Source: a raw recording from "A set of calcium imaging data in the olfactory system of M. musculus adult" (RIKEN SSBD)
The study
The authors used in vivo two-photon GCaMP imaging in adult mice, from sensory neurons to olfactory bulb mitral/tufted cells, to compare activity during nasal airflow and during odors at several dilutions.

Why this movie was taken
It is one trial of a concentration series that includes amyl acetate, ethyl hexanoate and blank trials. The mouse is living and tracheotomized, with artificial sniffing, one cycle per 0.6 s (inferred). GCaMP3 (brighter when calcium rises) is in mitral/tufted cells; that these are dendrites in glomeruli is inferred. Odor: amyl acetate 1:300, read from the file label. Stimulus times are not recorded; onset at about 55 s is inferred from signal timing in sampled trials of the series, and the end is unknown. Both panels show the same 509 x 24 µm strip. Top: fluorescence in gray. Bottom: dF/F against the mean of 48-53 s; black no change, red +30%, yellow +80%, white +150% or more, blue -25%, cyan -50%. 207 frames, 0.106 s apart, each the mean of 3 scans, from 48.0 to 69.8 s of a 73 s recording. No motion or bleaching correction, so movement or drift can look like a signal; detector offset is not subtracted.

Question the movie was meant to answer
Does fluorescence along the strip change around the inferred odor time, and if so where, when and in which direction?

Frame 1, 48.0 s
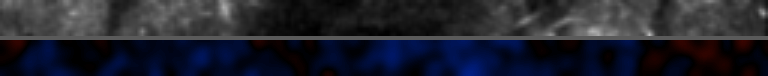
Mitral and tufted cells, the output neurons of the olfactory bulb, are at rest here before the inferred odor time. Each usually sends one apical dendrite into a single glomerulus, where axons of sensory neurons sharing one odorant receptor release glutamate onto it. Depolarization opens calcium channels and GCaMP3 brightens, while periglomerular and other local interneurons can restrain the same dendrites. The textured, brighter patches along the strip are probably glomerular tufts, separated by dimmer borders and by a broad, weakly labelled stretch in the middle; thin bright streaks beside that stretch look like dendrites running between patches.

Because the mouse is tracheotomized, artificial sniffing sets the airflow, and airflow alone can drive sensory neurons mechanically. Amyl acetate at 1:300 should test which glomeruli respond beyond that rhythm, and whether any are suppressed.

No patch is strongly active now. Most of the strip sits slightly below its own 48–53 s mean, most clearly in the dim middle, where a small baseline inflates noise, while one end patch is slightly above it. These weak differences may reflect sniff phase, spontaneous activity, noise or slight tissue movement; one frame cannot separate them.

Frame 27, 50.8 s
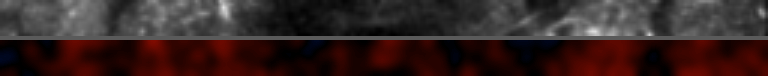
The mitral and tufted dendrites are still at baseline, but their calcium signal rises and falls with the artificial sniff. The glomerular patches on both sides of the dim stretch brighten and fade nearly together, by no more than about 10–15%, with peaks near 48.4, 49.0, 49.6, 50.2 and 50.8 s, one every 0.6 s. This regular spacing makes sniff phase, rather than random noise, the source of the earlier dip.

Each airflow pulse could mechanically excite sensory neurons feeding many glomeruli, as other work on mechanosensation in these neurons suggests (cited in PMC7378796), so their target dendrites depolarize together, with calcium clearance and local inhibition bringing them back. The dim middle peaks about 0.1 s before most patches and the bright patch beyond the oblique dendrites about 0.1 s after them, which argues against a uniform brightness change. Fine structures keep their sideways position, although rhythmic focus shifts remain possible. An odor response should outgrow or outlast this fluctuation in particular glomeruli, and none does yet.

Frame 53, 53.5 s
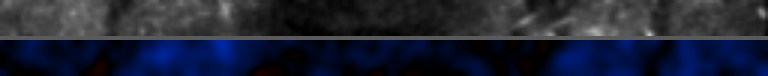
The mitral and tufted dendrites are still cycling around rest, and the dip at 53.5 s is the low phase of that rhythm, not odor-evoked inhibition. It precedes the inferred odor time and stays within roughly 10% of baseline in most patches. In the low phase, sensory input is probably weakest, so dendritic calcium is cleared, perhaps helped by periglomerular inhibition.

Troughs recur near 51.1, 51.7, 52.2, 52.9 and 53.5 s, with a peak between each pair, so the period is the 0.6 s of the artificial sniff. The rhythm is present in every glomerular patch, strongest in the patch on the near side of the dim middle, where it swings by about 14% from trough to peak. A drive shared by all glomeruli, such as airflow-evoked sensory input, would produce this.

The bright patch beyond the oblique dendrites runs about 0.1 s behind most others, peaking near 52.1 and 52.7 s. Glomeruli may differ in sniff phase, as known from other recordings, although a difference this small could also come from movement.

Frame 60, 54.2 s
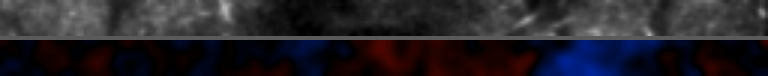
The mitral and tufted dendrites, still before the inferred odor time, go through about one full cycle of the resting fluctuation. Most glomerular patches are low at 53.5 s, slightly above their mean at 53.7 s, low again at 54.0–54.1 s and recovering by 54.2 s. That is one more 0.6 s artificial sniff, and sensory input evoked by each airflow pulse could drive it.

The fall is gradual: the patch on the near side of the dim middle goes from about 4% above its mean at 53.7 s to 9% below at 54.0 s. GCaMP3 fluorescence decays over about 0.25 s in beating heart cells (PMC4630588), so calcium clearance between sniffs could follow such a rhythm. Sniff- or breathing-linked focus changes could still add to it.

The patch beyond the oblique dendrites lags: it is still low at 53.6 and 54.2 s, when the far end patch and part of the middle have already risen. This may be a later sniff phase. No glomerulus shows an odor response yet.

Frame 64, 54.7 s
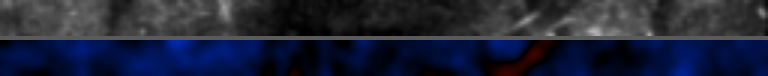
The mitral and tufted dendrites complete another resting cycle just before the inferred odor time. Most glomerular patches peak weakly near 54.3 s, and almost the whole strip is below its mean by 54.7 s. With troughs near 53.5, 54.0–54.1 and now 54.7 s, the 0.6 s period holds, as expected if each artificial sniff drives sensory input.

The patch just beyond the oblique dendrites lags again: it is still low at 54.3 s, slightly high at 54.5–54.6 s while its neighbours are falling, then low. A repeated lag of 0.1–0.2 s could mean its sensory neurons, or local inhibition, act at a later sniff phase.

One oblique dendrite brightens slightly, by about 8% at 54.3–54.6 s, while the tissue on either side falls with the trough. It stays in the same place, so a sideways shift is unlikely; a small focus change or weak spontaneous calcium entry in that process could each produce it. The widespread dip is no deeper than earlier ones, so it is not evidence of odor-evoked inhibition.

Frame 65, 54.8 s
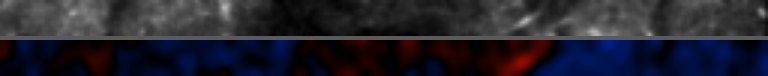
The mitral and tufted dendrites are leaving the 54.7 s trough unevenly, as in earlier resting cycles, and probably without odor input yet. Part of the end patch farthest from the oblique dendrites and much of the weakly labelled middle rise slightly above their mean, while the glomerular patch just beyond the oblique dendrites falls further, to about 7% below. Its delayed trough fits the lag seen before, and a later arrival of sniff-driven excitation, or stronger local inhibition, could produce it.

The strongest rise, roughly 10–15%, follows one oblique dendrite and stops at its edge, against the falling patch. The dendrite and the fine structures in that patch keep their positions to within about 0.1 µm, so the pair is not made by bright processes sliding sideways. The dendrite may belong to a cell with its own weak activity, or may have come slightly nearer the focal plane. The change is too small and brief to count as an odor response, which should persist through several sniff cycles.

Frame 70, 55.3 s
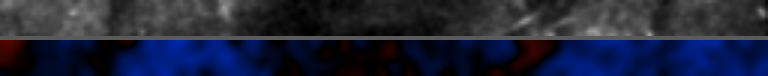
The mitral and tufted dendrites pass through one more resting-type cycle as the inferred odor time arrives, with no odor-evoked excitation yet. Most glomerular patches sit weakly above their mean at 54.9–55.0 s and fall below it by 55.2 s, about 0.6 s after the previous peak and trough, so the sniff rhythm continues. The patch beyond the oblique dendrites lags again, recovering only to about baseline at 55.0 s.

Recovery by 55.3 s is uneven: the farthest end patch and the dim middle return toward their mean, but the patch between them falls further, to about 11% below, and both patches beyond the oblique dendrites reach about 10% below. These are slightly deeper than any earlier trough. Odor-driven suppression could begin this way, but one deep trough also fits sniff phase or movement; suppression should hold the patches down through the next peak.

The oblique dendrite's small rise fades from about 9% at 55.0 s to near baseline by 55.2 s, so it was brief.

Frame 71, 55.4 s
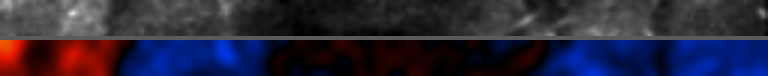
Mitral and tufted dendrites in the end patch farthest from the oblique dendrites are probably beginning a stimulus-evoked excitation. In about 0.1 s this patch goes from near its mean to roughly 35% above it in an outermost zone and 20% in an inner zone, with a weaker strip between, exceeding its earlier fluctuations. Amyl acetate binding would open cAMP-gated channels in sensory neurons, whose axons release glutamate here; the dendrites then depolarize and admit calcium. Two zones could be two glomeruli, or uneven dendrite density in one. In a blank trial of the series the inner zone and the strip also brighten at this time while the outermost zone hardly does, so the outer response is the better candidate for amyl acetate and the inner one may partly follow a change in airflow or a trace contaminant.

The rise stops at the dim border, and the neighbouring patch stays about 12% low, as do those beyond the oblique dendrites. Such selectivity fits receptor-specific input and is hard to get from a shared sniff cycle or uniform focus shift. The surrounding dip may be suppression or just the sniff trough.

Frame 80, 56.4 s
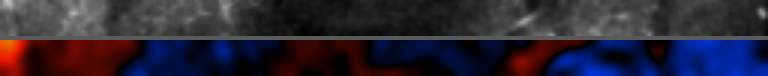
The mitral and tufted dendrites of the end patch now hold their excitation across two sniffs, so stimulus-evoked calcium entry is much likelier than a passing movement. Its inner zone peaks near 55.5 s at almost 30% and again near 56.0–56.1 s at about 25%, dipping between them and to about 11% by 56.4 s. The outer zone follows the same timing and reaches about 65% at its core, locally 80%. Pulses 0.6 s apart, in the phase of the resting rhythm, fit receptor current renewed by each sniff, with calcium cleared between.

The neighbouring patch stays flat at 12–15% below baseline from 55.5 to 56.3 s, without the resting peaks due near 55.5 and 56.1 s, and the patches beyond the oblique dendrites also lose their rhythm. A displacement would leave the rhythm in place, so reduced sniff-driven input or inhibition explains this better. In other recordings, suppressed dendrites nearly always received less glutamate (PMC8059884), so quieter sensory terminals are at least as likely as inhibition of the dendrites. The neighbour nears baseline at 56.4 s; those beyond remain low.

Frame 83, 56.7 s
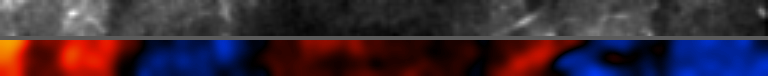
The end patch's mitral and tufted dendrites are excited again, by what is probably the third stimulus-laden sniff. The inner zone climbs from about 11% above baseline at 56.4 s to nearly 30% by 56.6–56.7 s, and the core of the outer zone recovers from about 40% to 55–60%. This comes about 0.6 s after the 56.0–56.1 s peak, so the dip between them was a gap between airflow pulses rather than adaptation ending the response. Each pulse would renew receptor current and glutamate release before dendritic calcium is fully cleared. Fine processes brighten in place over about 0.2 s, favoring calcium entry over displacement. The strip between the zones rises only to about 12%, which supports two glomeruli but does not prove it.

The neighbouring patch keeps most of its recovery, staying 3–7% low through this rise, so its suppression is lifting even while the end patch is strongly active. The farther patch beyond the oblique dendrites stays flat, about 15% low. One oblique dendrite climbs to about 20%, in place, the first sign of a rise outlasting a sniff there.

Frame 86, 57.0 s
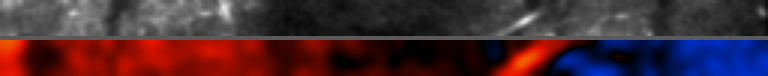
The neighbouring glomerular patch switches from suppression to probable excitation of its mitral and tufted dendrites. It is about 5% low at 56.8 s, slightly above its mean at 56.9 s, and roughly 20–25% above by 57.0 s, exceeding its resting peaks. Its fine processes and the bright streak at its far edge brighten in place, favoring calcium entry. Meanwhile the end patch fades between airflow pulses, its inner zone from nearly 30% to under 20% and its outer core to less than 40%.

Before odor these two patches peaked together; now the neighbour rises about 0.3 s after the end patch, half a sniff later. This could mean that direct odor input arrives late in the sniff and builds over cycles, or that suppression relaxes and allows rebound.

The patches beyond the oblique dendrites stay low, about 7% and 16%, so excitation is not global, although a short fine process within the nearer one stands out brighter than its surroundings. One oblique dendrite climbs steadily to about 40% without moving sideways, which makes calcium entry in that process plausible.

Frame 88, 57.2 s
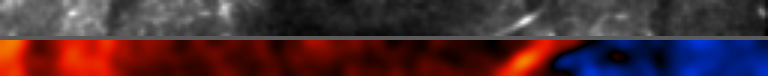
The end patch's mitral and tufted dendrites are excited by what is probably the fourth stimulus-laden sniff. The inner zone climbs from less than 20% above baseline at 57.0 s to about 32% by 57.2 s, and the outer core from nearly 40% to almost 50%, about 0.6 s after the previous rise. Renewed glutamate release on each airflow pulse explains this well, and the strip between the zones again lags behind both.

The neighbouring patch falls at the same time, from about 20% to 11%, while staying above its earlier suppressed level. Inhibition driven by the active end patch could produce this opposite timing, but so could a later sensory drive that has ended for this sniff. Halving in about 0.2 s is quick, but GCaMP3 decay times near 0.25 s have been measured in heart cells (PMC4630588), so calcium clearance can largely explain it.

The patches beyond the oblique dendrites remain about 8% and 14% low, without following the sniff, which fits continued suppression of their sensory drive better than displacement.

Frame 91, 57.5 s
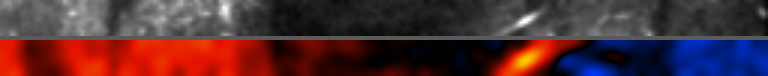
The neighbouring patch's mitral and tufted dendrites are excited again, one sniff after their first rise. They are about 8% above baseline at 57.3 s and climb through 13% to about 31% at 57.5 s, beyond the 57.0 s peak. Meanwhile the end patch fades, its outer zone from about 42% to 30% and its inner zone slightly below 30%, as calcium is cleared between pulses.

This second opposite-phase rise suggests that the two glomeruli are driven at different sniff phases, through later receptor input or delayed release from inhibition. Movement alone is an unlikely cause, because the two patches moved in phase before odor and the fine processes brighten in place.

The farther patch beyond the oblique dendrites stays about 14% low and the nearer one about 6%, neither following the sniff. One oblique dendrite climbs further, to more than 50% and locally near 70%, while the dim middle beside it falls toward baseline. Its smooth, local climb over about a second, without a sideways shift, fits calcium building up in that process, though a focus change could add to it.

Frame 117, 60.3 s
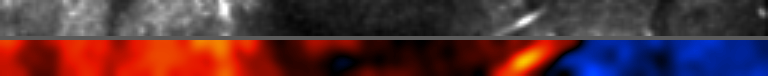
The neighbouring patch's mitral and tufted dendrites build into the stronger response by pulsing once per sniff from a rising floor. Their peaks grow from about 38% above baseline at 57.6 s to 47% at 58.2 s, 57% at 58.8 s and 60% at 60.0–60.1 s, while the troughs rise from about 24% to 36%, where they stand at 60.3 s. Receptor input probably renews calcium entry before clearance finishes, so signals summate over sniffs; reduced inhibition could help.

The end patch keeps pulsing half a sniff out of step, its inner zone peaking at 35–38% until 58.6 s and near 30% afterwards, with troughs near 17–20%. Both patches are active in overlapping parts of the cycle, so strict mutual exclusion is unlikely. Its lower peaks fit adaptation or growing inhibition.

The patch just beyond the oblique dendrites sinks further, from about 9% to 14% low, and the farther one stays near 15%; neither shows the sniff rhythm it had at rest. That loss fits continued suppression of sensory drive better than a lasting displacement. One oblique dendrite holds near 50–60% in place, barely following the sniff.

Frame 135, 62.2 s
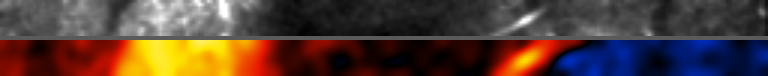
The neighbouring patch's mitral and tufted dendrites now dominate the response, while the end patch's excitation wanes. The neighbouring patch peaks near 62% above baseline at 60.6 s and 64% at 61.2 s, dipping to 40–50% after each, then reaches about 78% at 61.9 s and stays near 77% at 62.2 s without the dip that was due. Glutamate release on each sniff probably adds calcium faster than the dendrites clear it. The rise stops at the patch's borders, as expected for one glomerulus's receptor input.

The end patch's inner zone still pulses to about 30% at 60.8, 61.3 and 61.9 s, then drops to 17%, and its outer zone to about 15%. Receptor adaptation, inhibition recruited by the stronger glomerulus, or weakening odor could explain this. The opposite timing holds until 61.6 s and then breaks: both patches are high together at 61.9 s, so the sniff pattern of the drive has changed.

The oblique dendrite stays near 50–60% with only small fluctuations. The patches beyond it stay about 13–15% low until 61.9 s, then ease to about 10% at 62.2 s.

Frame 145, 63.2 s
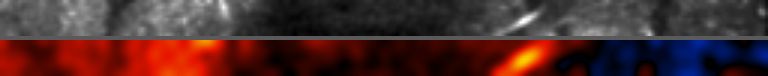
The neighbouring patch's mitral and tufted dendrites are losing their excitation, probably because calcium entry no longer keeps pace with clearance. The patch holds near 75% above baseline until 62.4 s, drops to roughly 55% by 62.7 s, pauses until 62.9 s, then reaches about 32% at 63.2 s. The decline spans more than one sniff without a clear rebound and is slow enough for GCaMP3. Its bright edge streak dims in place, favoring calcium over displacement. Odor ending, receptor adaptation or growing inhibition could cause it. Odor ending is the likeliest, because the end patch has also just fallen, and a different glomerulus excited by ethyl hexanoate in other trials of the series loses its response from about 61.5–62 s.

The end patch's inner zone edges up from about 10% to 20% as its neighbour fades, consistent with relief from lateral inhibition or another sniff pulse.

The patches beyond the oblique dendrites become less low at 62.7 and 63.2 s, when the dim middle also rises, so their sniff rhythm is returning. The oblique dendrite stays near 55–60%, without following the neighbouring patch's fall.

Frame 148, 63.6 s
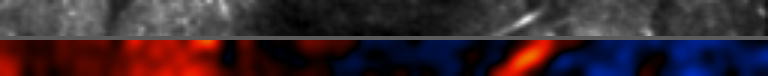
The mitral and tufted dendrites of both responding glomeruli lose calcium together, probably in a sniff trough superimposed on a fading odor response. The end patch's inner zone falls from about 25% above baseline at 63.2 s to roughly 10% by 63.5–63.6 s, while its outermost edge stays higher. The neighbouring patch slips only from about 35% to 25–30%, so its steep decline has slowed, as expected when residual calcium is cleared or weaker sniff-driven entry continues.

Because the end patch falls while its neighbour is also fading, its small rise at 63.2 s was more likely a sniff pulse than the relief from lateral inhibition I suggested.

The dim middle drops below its mean and the patches beyond the oblique dendrites become more uniformly low, reversing their partial recovery. A dip shared this widely fits sniff phase or movement better than new, glomerulus-specific inhibition. The oblique dendrites also weaken, from about 75% to 50%, but keep their place, so calcium loss or a focus change could explain it.

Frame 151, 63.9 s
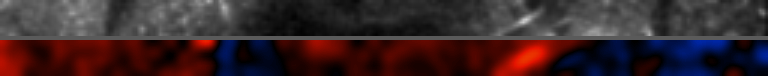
The neighbouring patch's mitral and tufted dendrites have almost lost their odor-evoked calcium. They fall smoothly from about 25–30% above baseline at 63.6 s to roughly 5–10% by 63.9 s, with parts at baseline, so the slowing I noted at 63.6 s was only a pause. Clearance is now outpacing calcium entry, as expected if receptor input has ended or adapted; with no recorded odor offset, the two cannot be separated. The patch's far border dips below its mean from 63.8 s, perhaps through inhibition, but such a narrow dip beside a raised edge also fits a small displacement.

The end patch's inner zone briefly rises from about 10% to nearly 20% at 63.7–63.8 s, about 0.6 s after its 63.2 s rise, consistent with weak residual sniff drive. The dim middle also rises and the patches beyond the oblique dendrites become less low by 63.9 s, so a shared sniff or movement component persists. The oblique dendrites weaken further, to about 40%.

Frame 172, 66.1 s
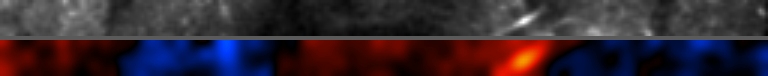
The neighbouring patch's mitral and tufted dendrites finish their excitation and fall below rest. They are near baseline at 64.3–64.6 s, then mostly below it from 64.9 s, reaching roughly 10% low at 66.1 s. Calcium entry is probably now less than before the odor, through lingering inhibition, afterhyperpolarization or depressed sensory input. Their sniff rhythm is weak, swinging by only about 3% from trough to peak against 14% at rest, which fits reduced sensory drive or damped excitability.

The far border and its bright streak fall deepest, the streak from about 5% to nearly 20% low. This narrow band led the decline and extends past the patch, so a small displacement or focus drift probably adds to the suppression.

The end patch stays weakly raised, its outer zone about 10–15% and its inner zone near baseline to 12%, which fits slow clearance, weak drive or drift. The oblique dendrite recovers from about 35% to 45–50%, so its weakening at 63.6–63.9 s was not the end of its elevated signal. The patch just beyond it peaks once per sniff again, near 64.0, 64.6, 65.1 and 65.7 s, rising slightly above baseline, so its suppression has largely lifted.

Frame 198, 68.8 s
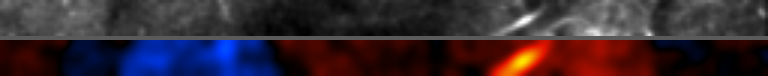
The mitral and tufted dendrites of both responding patches now carry less calcium signal, while the patch just beyond the oblique dendrites recovers. The neighbouring patch stays below rest throughout, deepening slightly to about 14% low. Because the undershoot spans several sniffs, trough timing alone cannot explain it; lingering inhibition or depressed sensory input could. Its bright far edge remains deepest, about 20% low, so focus drift may contribute there. The end patch fades, and its inner zone is near or slightly below baseline by 68.4–68.8 s, so its weak residual excitation has probably ended.

The patch beyond the oblique dendrites peaks with almost every sniff, near 66.4, 67.0, 67.6, 68.1 and 68.7 s, growing unevenly from about 5–8% to 16% above baseline. This fits returning sniff-driven input, perhaps overshooting as odor-evoked suppression lifts. The last rise stops at the patch's dim border and the farther patch only nears baseline, which suggests glomerular selectivity. One oblique dendrite strengthens at about the same time, from near 35% to 45%, so a shared focus change remains possible, and slightly stronger peaks do not establish rebound or a late odor response.

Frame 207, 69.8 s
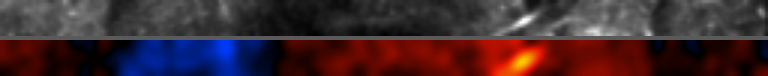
The mitral and tufted dendrites have returned to sniff-paced fluctuation without fully returning to rest. In the patch just beyond the oblique dendrites, the signal falls from about 15% above baseline at 68.8 s to 2–5% at 69.1–69.2 s, rebounds to 22% at 69.4 s, then halves by 69.6 s and is rising again at 69.8 s. Those peaks lie one 0.6 s sniff apart. The dim middle peaks about 0.1 s earlier, near 69.2–69.3 s, recalling the lead it had before odor. The restored order and size of this rhythm fit sensory drive recovering on each airflow pulse; halving in 0.2 s is quick but near the speed at which GCaMP3 can dim, and a small movement could add to it. The oblique dendrite weakens from 69.2 to 69.5 s, through this patch's peak, making simple shared movement less convincing.

The neighbouring glomerulus remains about 11–17% low with only a weak rhythm, while the end patch's inner zone hovers near baseline. Their excitation is over, but the cause of that undershoot remains unresolved.

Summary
Mitral and tufted cells carry olfactory bulb output. In each glomerulus, sensory axons sharing one receptor release glutamate onto their dendrites, calcium enters and GCaMP3 brightens, while local interneurons restrain them. From 48 to 55.3 s the dendrites fluctuated within about 10–15% of baseline once per 0.6 s artificial sniff, as airflow-driven input would produce. At 55.4 s the end patch brightened and pulsed with each sniff, its outer zone reaching about 65% at 56.0 s (locally 80%) and its inner zone 30–38%. Its neighbour first lay flat at 12–15% low, rose at 57.0 s, pulsed half a sniff out of step with the end patch, built to about 78% by 61.9 s, then faded to near baseline by 63.9 s. The end patch weakened meanwhile. Receptor input renewed by each sniff probably summed with slow calcium clearance, and odor ending near 62 s probably stopped it. The patches beyond the oblique dendrites fell 10–15% low and lost their sniff rhythm during the response, then regained both. From 64.9 s the neighbour fell below rest, staying 10–17% low from about 66 s to 69.8 s with little rhythm.

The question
The movie answers yes for increases and probably for decreases. The end patch rises from 55.4 s and its neighbour from 57.0 s, both outlasting several sniffs and exceeding resting fluctuations (compare 48.0 and 54.8 s with 57.0 and 63.2 s). Decreases occur in the neighbour before 57.0 s, beyond the oblique dendrites until about 63 s, and again in the neighbour at 69.8 s. Their loss of the sniff rhythm, with sideways movement of only about 0.2–0.3 µm, favors suppression over displacement, though focus drift is not excluded. Stimulus times are not recorded. In a blank trial of the series the end patch's inner zone also rises, by up to 40% near 55.9 s, and the farthest patch dips about 5–7%, so those changes are not wholly due to amyl acetate; the outer zone and the neighbour do not respond to the blank, and both respond to amyl acetate at 1:900. One oblique dendrite climbs from 56.3 s in this trial and at 1:900, so it probably carries some odor-evoked calcium, but here it stays bright to the end, which also fits a focus change.

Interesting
First, the neighbour rises about 1.6 s after the end patch and half a sniff later in phase, although the two were in phase at rest. At 1:900 it rises earlier, near 56.1 s, with the same phase shift. This could reflect suppression that is stronger at high concentration and is overcome by later input. I am confident of the delay and phase shift, less of the mechanism, since each dilution was compared once. Repeats with recorded sniff phase, and blocking local GABA receptors, would test it.

Second, excitation is followed by an undershoot in the same patch. It recurs in the neighbour at 1:900, is absent after the blank, and in ethyl hexanoate trials appears instead in the patch beyond the oblique dendrites, which that odor excites. This suggests lingering inhibition, afterhyperpolarization or depressed sensory release, with moderate confidence. Imaging glutamate or sensory terminals would separate these; elsewhere, suppressed mitral and tufted dendrites usually received less glutamate (PMC8059884).

Third, the patches beyond the oblique dendrites lose nearly all of their sniff rhythm during odor, and the nearer one later shows peaks of 16–22% near 68.7 and 69.4 s, possibly a rebound. The loss is clear; confidence in rebound is low to moderate, because a similar late rise at 1:900 supports it but movement could contribute. Longer, motion-corrected recordings with sniffing paused would show whether it persists.

